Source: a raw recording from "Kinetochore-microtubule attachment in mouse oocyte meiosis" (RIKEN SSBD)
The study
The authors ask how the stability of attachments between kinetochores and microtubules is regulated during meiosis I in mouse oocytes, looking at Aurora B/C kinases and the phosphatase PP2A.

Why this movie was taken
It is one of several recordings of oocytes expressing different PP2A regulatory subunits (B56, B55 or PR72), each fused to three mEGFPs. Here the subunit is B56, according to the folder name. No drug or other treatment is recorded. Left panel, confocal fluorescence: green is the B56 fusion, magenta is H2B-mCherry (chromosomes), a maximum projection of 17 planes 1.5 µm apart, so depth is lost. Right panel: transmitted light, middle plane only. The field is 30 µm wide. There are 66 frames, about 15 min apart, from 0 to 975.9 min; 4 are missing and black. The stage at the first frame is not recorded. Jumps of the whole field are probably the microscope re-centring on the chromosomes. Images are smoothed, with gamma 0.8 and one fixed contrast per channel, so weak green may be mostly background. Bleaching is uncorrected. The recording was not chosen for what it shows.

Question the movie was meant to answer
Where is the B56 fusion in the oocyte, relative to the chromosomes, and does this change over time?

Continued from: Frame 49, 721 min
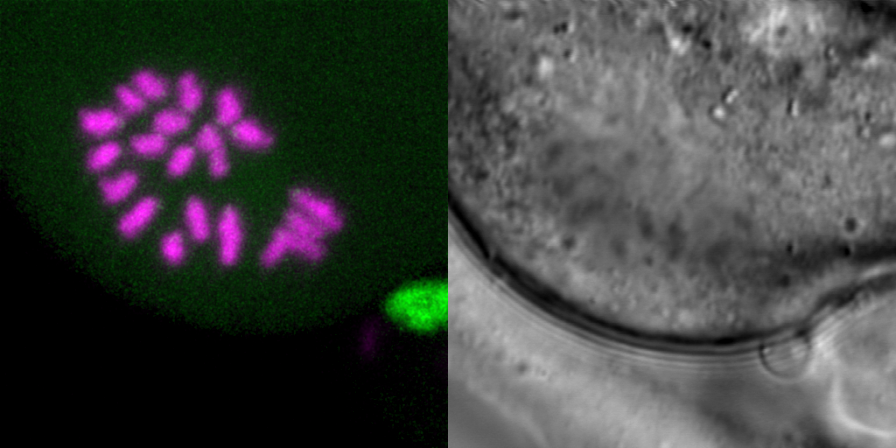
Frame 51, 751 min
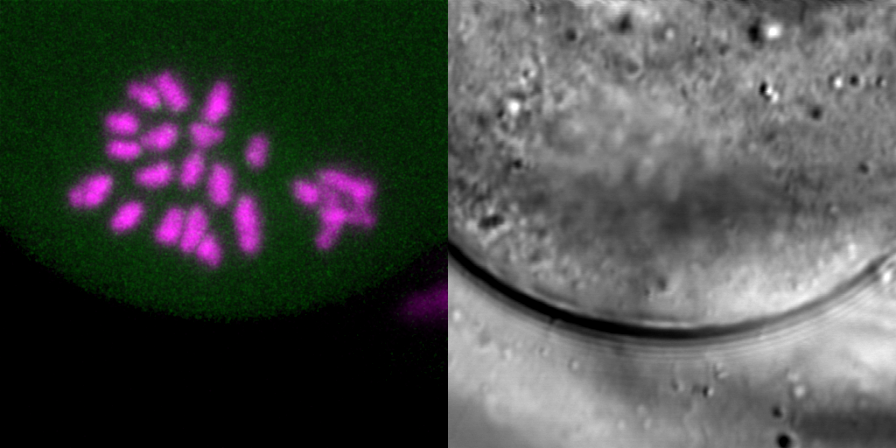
The oocyte is still in prometaphase II, with its chromosomes being moved individually rather than gathered at an equator. One dim rod that overlapped a neighbour at 721 minutes has pulled free by 736 and stands alone at 751, while three rods at the side nearest the cortex come to lie against one another. Short-lived or one-sided microtubule attachments probably drive these exchanges. The crowded group stays about 6 µm from the nearest rods, slightly farther than before, so it is not joining the main set. The radial arrangement has become less regular, weakening the idea of a plate seen along the spindle axis. No paired sets of chromatids appear, so nothing suggests anaphase II.

The B56 fusion keeps its chromosome foci: about 16-18 are visible at 736 and 751 minutes, mostly at one tip of a rod and usually the tip facing the group's centre. Their persistence while the rods move shows that they travel with the chromosomes, as centromere or kinetochore binding should. The crowded group also carries them. In an oocyte whose attachments still look unsettled, this places the phosphatase subunit where it could oppose Aurora B/C, but the movie does not report its activity.

The B56 midbody leaves view by 736 minutes along with the polar body junction, so this says nothing about its loss; H2B in the probable polar body reappears at 751. Diffuse B56 becomes somewhat stronger, probably with depth.

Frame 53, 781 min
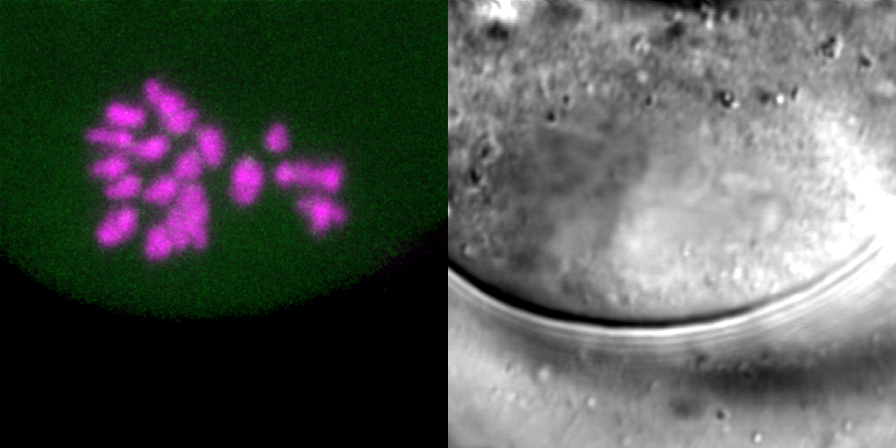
The oocyte is still in prometaphase II, with its chromosomes redistributing but not forming a plate. The main set changes little by 766 minutes, then contracts from about 13 by 13 µm to 9 by 12 µm by 781, as several rods near the cortex merge into one clump. On the far flank many rods now lie roughly parallel, pointing toward the side group. Shared pull along spindle microtubules could arrange them this way, but turning of the spindle could also narrow the set and overlap its rods in projection.

The side group opens into a short row and a separate lobed body, while a thick body, possibly two overlapping rods, now lies between it and the main set. This weakens my earlier statement that the group is not joining. The two groups are too unequal to suggest anaphase II.

The B56 foci persist on both groups, about 20 at 766 minutes and 15 at 781, when some merge in the crowded clump. Nearly every isolated rod shows one at 766, and the thick body carries an especially bright one at its end by 781, so chromosomes that are still out of place keep B56 at their probable centromeres. Diffuse B56 also persists; the midbody remains out of view.

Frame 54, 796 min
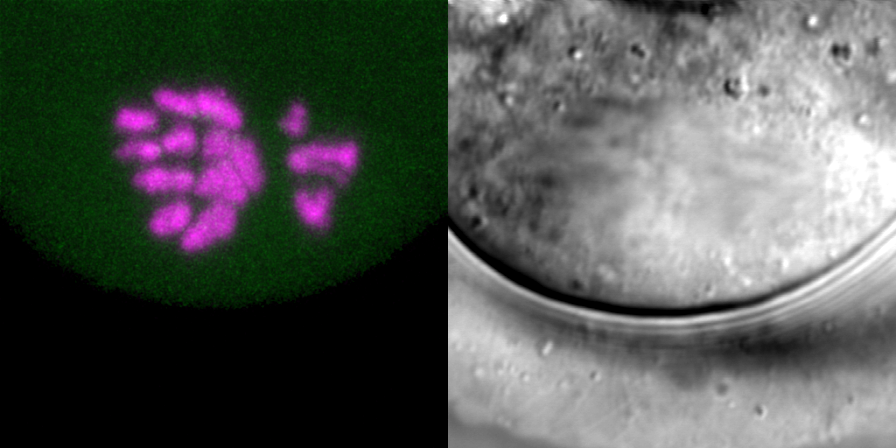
The oocyte remains in prometaphase II, and the thick body that lay between the two chromosome groups has probably joined the main set, since it no longer stands alone and the edge facing the side group is now crowded. There, overlapping chromosomes form a dense band about 3-4 µm wide, while on the far flank several rods stay nearly parallel, pointing into it. The persistence of this shared direction over 15 minutes favours alignment along spindle microtubules, with the band perhaps an early gathering zone, although projection or spindle turning could also produce it.

The side group keeps its three parts, but the gap to the main set narrows from about 3 to 1.5 µm, mainly through the thick body's absorption and the main set's approach. This again favours slow congression over anaphase II, as the groups remain very unequal.

The B56 fusion still marks the main set with about 13-16 foci, on the parallel rods and within the dense band, above a diffuse signal throughout the cytoplasm. None stands out on the side group in this frame; depth or turning could explain that, since those chromosomes carried foci 15 minutes earlier.

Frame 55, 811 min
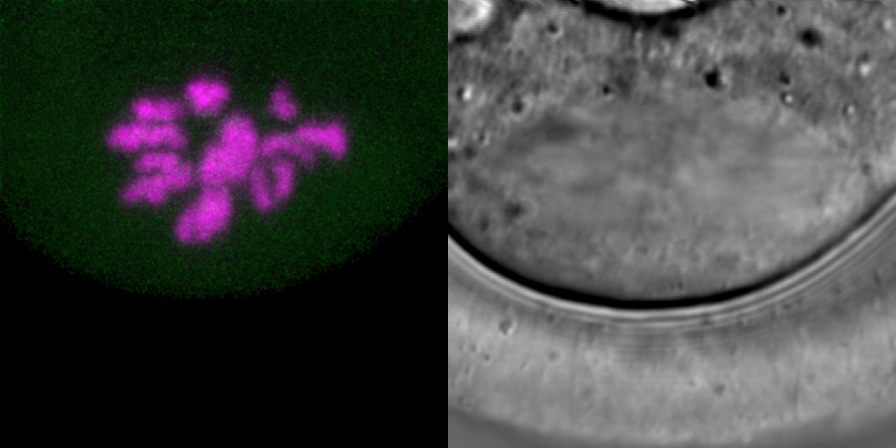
The oocyte is still in prometaphase II, and the side group has now met the main set, supporting slow congression rather than anaphase II. The gap of about 1.5 µm has closed in projection: the side group's row reaches toward a central clump, and its lower lobe resolves into a V-shaped body, probably two chromosomes or one sister pair seen from a new angle. The total span stays near 16 µm, so chromosomes are filling the middle rather than the whole set shrinking.

The dense band has reorganised into this clump, which lies near the middle of an elongated granule-poor zone running roughly parallel to the cortex, with faint lengthwise streaks. That zone is probably the spindle, making the clump a plausible forming equator, with flanking rods still nearer the poles. Turning of the spindle could also produce the overlap, and no plate exists yet.

The B56 foci are fewer and fainter, about five, as the diffuse signal also dims. Both fall together, so a shift in depth is as likely as loss from the centromeres; the chromosomes together remain brighter in B56 than the cytoplasm beside them.

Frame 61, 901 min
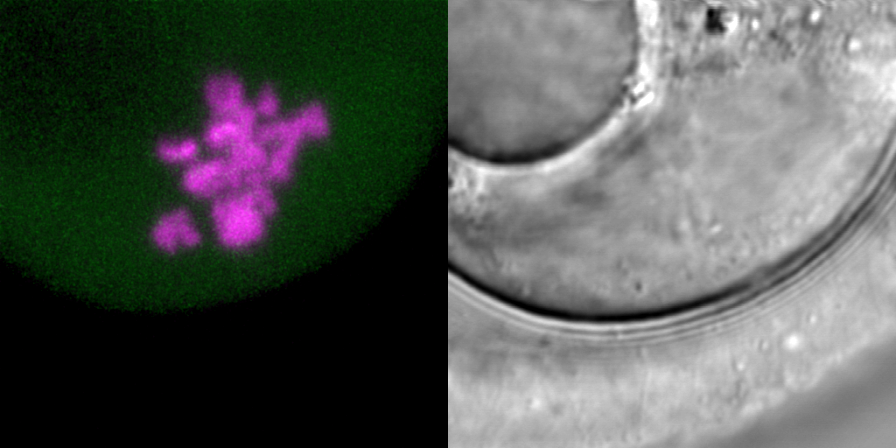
The oocyte is continuing prometaphase II, with its chromosomes gathering toward a forming equator. The V-shaped body first separates into two slender rods by 826 minutes, so it was probably two chromosomes. Until 841 minutes the main set is a block of rods parallel to the spindle. Most of the change follows by 871, as rods from both flanks crowd into a band running roughly across the granule-poor zone. The set shortens along the spindle from about 16 to 12 µm but remains about 12 µm across it, as expected if kinetochores are being drawn toward the middle, although spindle turning could contribute. A body separates by 871 on the side opposite the former side group and stays apart, so congression is incomplete and uneven.

The B56 foci are visible again, about 6-12 per frame, and many now run together into short bars inside the crowded band, as clustering centromeres would. This supports a forming equator, although overlap in projection could also merge them. Diffuse B56 looks slightly stronger. It is weaker over a large, sharply outlined rounded body that moves closer to the spindle; cytoplasm surrounds it, so it is probably a vacuole or droplet inside the oocyte rather than another cell.

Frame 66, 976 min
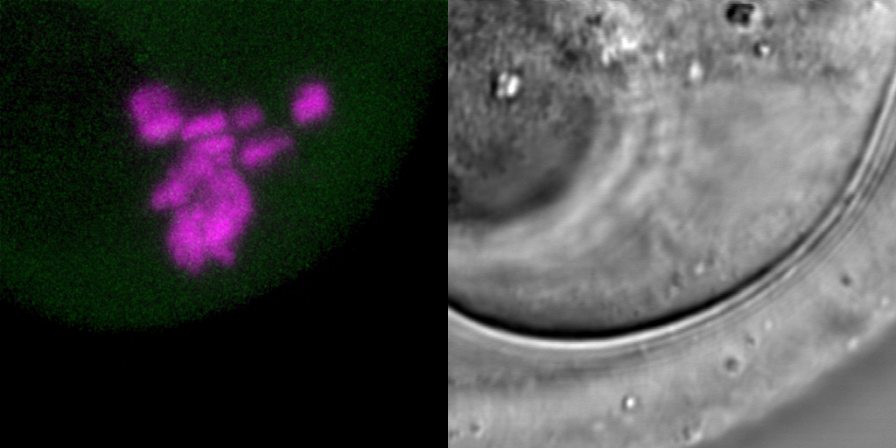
The oocyte is still in prometaphase II at the end of the movie, and its congression is not holding: as some chromosomes join the group, others leave it. The body that stood apart at 901 minutes is gone by 916, probably absorbed into the cortex-side clump. Meanwhile a round body separates at the deeper end and drifts outward, acquiring a neighbour by 976. On the opposite flank, an arm of chromosomes stretches by 946 and leaves one body isolated, roughly 3 µm from its nearest neighbour. This weakens my reading at 901 minutes of steady gathering. The outliers flank the band along the probable spindle axis, as unstable or one-sided attachments could produce. Almost nine hours have passed since anaphase I, whereas other mouse oocytes needed about 70 minutes for prometaphase II (PMC6680117). Overexpression or light damage could contribute to this delay, but this movie cannot say.

The B56 foci largely fade from 916 minutes, to one or two per frame, as the diffuse signal dims. Chromosomes are still about a quarter brighter in B56 than the cytoplasm beside them, and one outlying cluster keeps a blurred bright patch at 976. Overlap, blur or depth may therefore hide foci that remain, and real loss cannot be separated from this. Across the recording, the fusion has concentrated at the midzone and midbody and, in meiosis II, at probable centromeres.

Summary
Meiosis requires kinetochores to capture microtubules, with Aurora B/C loosening attachments and PP2A opposing it. This oocyte began in prophase I with an intact germinal vesicle, which broke down within 15 minutes. Chromatin condensed into bivalents by 75 minutes, and these spread by 135, probably pushed by unlabelled microtubules. They exchanged neighbours for hours, then from about 285 to 390 minutes increasingly shared one orientation, suggesting a bipolar spindle, but no plate was seen.

Anaphase I was very probably under way at 450 minutes, when the main H2B-mCherry set shrank by roughly 40% and a second set appeared about 16 µm away, and it was clear by 465, with B56 between the sets. The B56 patch flattened into a probable midbody by 525 minutes. The oocyte's chromosomes went directly into meiosis II, with no nucleus re-forming, while the polar body received the other set. At 721 minutes about 20 rods stood apart, most carrying a B56 focus at one tip. They partly gathered by 901, but outliers remained at 976, so the movie ends in prometaphase II.

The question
The B56 fusion changes place with the stage. In prophase I it is mainly cytoplasmic and weaker over the nucleus, and it fills that region once the envelope breaks down. In early prometaphase I it is diffuse, without foci. From about 270 to 345 minutes a few faint specks lie on bivalents and almost none in the cytoplasm, so weak binding is likely but near the limit of detection. At anaphase I it concentrates between the separating sets (450-465 minutes), then in a compact midbody patch by 525, seen there again from 631 to 721.

In meiosis II it forms distinct foci on chromosomes: a few from 676-691 minutes, about 16-20 per frame from 706 to 766, fewer to 901, and only one or two in the last frames. On isolated rods they sit mostly at one tip, where mouse centromeres lie, and face the group's centre. Other oocytes with this fusion also enrich it on meiosis II chromosomes, one with clear foci and one as a broader signal, whereas the B55 and PR72 oocytes compared did not show a similar enrichment; the B55 recording did not reach meiosis II.

Centromere and kinetochore cannot be separated without a marker. Changing depth and dim signal mean that absence of foci, especially from 420 to 660 minutes, is not proof of absence, and intensity trends are unreliable.

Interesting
1. B56 foci are far clearer in meiosis II than in meiosis I, although H2B is no brighter then, so bleed-through does not explain them. Recruitment may rise between the divisions, or better depth near the cortex may reveal it. I am confident of the foci, and unsure of the rise. Shugoshin 2 and BubR1 could each recruit B56. Co-imaging a kinetochore and a centromere marker, fixed staining of endogenous B56 at both stages, and B56 mutants unable to bind either partner would test this.

2. B56 persists at the midbody for hours after anaphase. PP2A-B56 may act in cytokinesis or midbody maintenance. The localisation is clear and recurs in the other B56 oocytes; its function is a guess. Imaging mEGFP alone and depleting KIF4A would test it.

3. Meiosis II chromosomes gather without holding a plate: a side group stays apart from 721 to about 796 minutes before merging, and outliers reappear by 976, despite B56 at probable centromeres. Attachments may be unstable, perhaps through excess B56 or light damage. Another oocyte with the same fusion gathered its chromosomes into a band, so the fusion alone need not cause this. I am fairly sure congression is incomplete, but unsure why. Tubulin and kinetochore markers, cold-stable microtubule assays, lower doses and unimaged controls would help.

4. Bivalents align with a shared axis before congressing, and no plate was seen before anaphase I. Pull may orient homologues before they reach the equator. Confidence is moderate for alignment and low for a missing plate, since depth shifted before anaphase. Three-dimensional kinetochore tracking with shorter intervals would settle this.

